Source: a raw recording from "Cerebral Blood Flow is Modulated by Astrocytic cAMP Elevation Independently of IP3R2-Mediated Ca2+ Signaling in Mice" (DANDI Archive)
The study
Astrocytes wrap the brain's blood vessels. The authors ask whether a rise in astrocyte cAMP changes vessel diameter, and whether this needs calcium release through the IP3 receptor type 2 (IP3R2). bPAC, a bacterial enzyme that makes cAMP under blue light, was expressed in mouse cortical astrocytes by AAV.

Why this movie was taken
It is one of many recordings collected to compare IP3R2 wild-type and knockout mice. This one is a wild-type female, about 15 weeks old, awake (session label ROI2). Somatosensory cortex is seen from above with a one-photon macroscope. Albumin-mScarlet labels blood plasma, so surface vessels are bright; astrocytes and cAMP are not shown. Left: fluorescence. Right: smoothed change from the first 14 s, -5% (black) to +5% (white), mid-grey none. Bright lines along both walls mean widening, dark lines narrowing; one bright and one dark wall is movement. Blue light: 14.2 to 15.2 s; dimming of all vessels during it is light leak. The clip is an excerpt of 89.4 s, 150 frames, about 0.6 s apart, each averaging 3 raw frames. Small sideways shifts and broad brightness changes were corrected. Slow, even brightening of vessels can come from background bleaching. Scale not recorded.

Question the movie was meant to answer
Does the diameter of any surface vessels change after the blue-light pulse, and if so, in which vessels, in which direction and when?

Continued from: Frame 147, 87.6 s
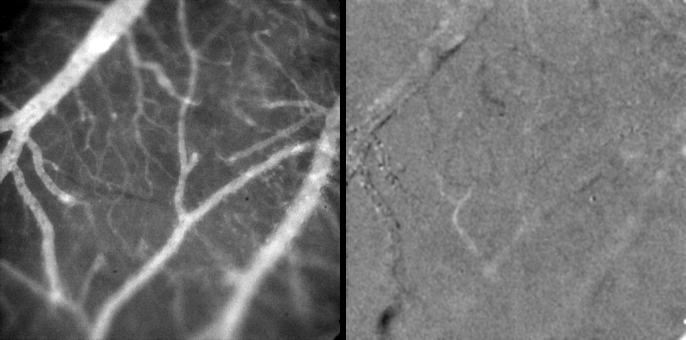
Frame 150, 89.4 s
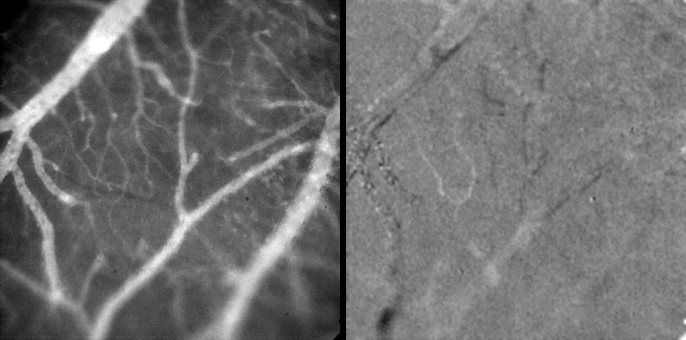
The branched vessel ends the recording with one more brief narrowing, about 74 s after the pulse, already partly reversed by the last frame. Dark lines appear along its right arm, upward branch and twig at 88.2 s and are paired and deepest at 88.8 s. By 89.4 s they are faint while the stem is diffusely brighter. The stem darkened mainly along one wall, so movement contributes there; smooth muscle probably contracts in the arms.

The fine forked vessel stays bright, but its brightest segments shift between its upper arms and lower stretch from frame to frame. That fits changing plasma and red-cell content better than steady dilation, though focus could contribute.

Overall, the branched vessel, probably an artery, swings both ways before and after the light. Its largest dilations come late, from about 26 s after the pulse, but each collapses, and neither trunk clearly changes calibre. This single trial, with its short baseline, shows no sustained cAMP-driven diameter change and cannot exclude a small or intermittent one.

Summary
Pial arteries regulate blood supply to the cortex through smooth-muscle tone, which neurons, arousal, pressure and astrocyte endfeet can all influence. Veins mostly follow passively. Here plasma albumin outlines the lumens, so paired wall changes report diameter. The branched vessel between the two trunks, probably an artery, never held a steady calibre. Before the light it already swung about 5% either way, narrowing at 3.0 s, widening at 4.8 and 12.0 s and narrowing at 13.8 s. After the pulse it widened by 8% at 16.2 s, narrowed at 18.0 s and widened again at 22.8 s. From about 29 to 44 s it stayed mostly wide, averaging 4 to 5% above rest and ending in its largest dilation, about 14% at 41.4–43.2 s. Two further dilations of about 12% followed at 66.6 and 75.0 s, with narrowings of 4 to 7% between and after them, as at 45.0, 50.4, 57.0, 61.8, 70.8 and 77.4 s. It ended near rest after a brief narrowing at 88.8 s. Its branches mostly changed together, which suggests a shared drive such as arousal or pressure acting with smooth-muscle tone. The trunks, probably veins, brightened and moved slightly but kept their width within about 2%.

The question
Partly answered. The branched vessel changes diameter after the pulse, in both directions. Paired bright walls show widening at 16.2, 22.8, 33.6, 41.4, 53.4, 66.6 and 75.0 s; paired dark walls show narrowing at 18.0, 45.0, 50.4, 57.0, 61.8, 70.8 and 77.4 s. The three largest dilations are two to three times the largest swing before the light, begin about 26 s after the pulse, and each collapses within seconds. The only longer bias is the wide stretch from about 29 to 44 s, starting some 14 s after the pulse; it then disappears, and no lasting change remains. Neither trunk clearly widens or narrows. One trial with a 14 s baseline, no light-only control and no cAMP signal cannot attribute these changes to astrocytes or exclude an effect. A knockout recording from the same set also swings both ways before and after the light. In awake mice, small body movements drive much of the spontaneous arterial signal (PMC8802326), and blue light alone can dilate surface arterioles (PMC5290324). This recording by itself cannot test the need for IP3R2.

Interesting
1. The branched vessel's large dilations end almost at once along the whole tree (43.8, 67.8, 76.2 s), losing 7 to 9% of diameter in 0.6 s, faster than they rise. Width and lumen brightness fall together, so loss of focus is unlikely. Dark patches around the right trunk appear as these dilations start, and fine vessels there usually brighten near the fall, which could mark a body movement. The falls are clear; their cause is not. Faster imaging with pupil, locomotion and blood-pressure recording would separate contraction from a pressure drop.

2. A fine forked vessel brightens repeatedly, in shifting segments: at 13.2–14.4 s, starting before the light, and again at 76.8, 79.2, 84.0 and 87.6–89.4 s. Several of these coincide with narrowing of the artery. Plasma may be replacing red cells as flow through this vessel becomes uneven. I am moderately sure of the content change, but not of a stall. Two-photon line scans would measure red-cell flux.

3. A faint short vessel stub below the small vessels near the left trunk loses its plasma signal within one frame at 16.2 s, 1 to 2 s after the pulse, and never recovers. Its neighbours do not dim, which argues against a general focus change. Packed red cells or blocked flow are possible. The step is clear; any link to the light is a guess from one event. Repeat trials with and without light, and depth stacks, would test it.

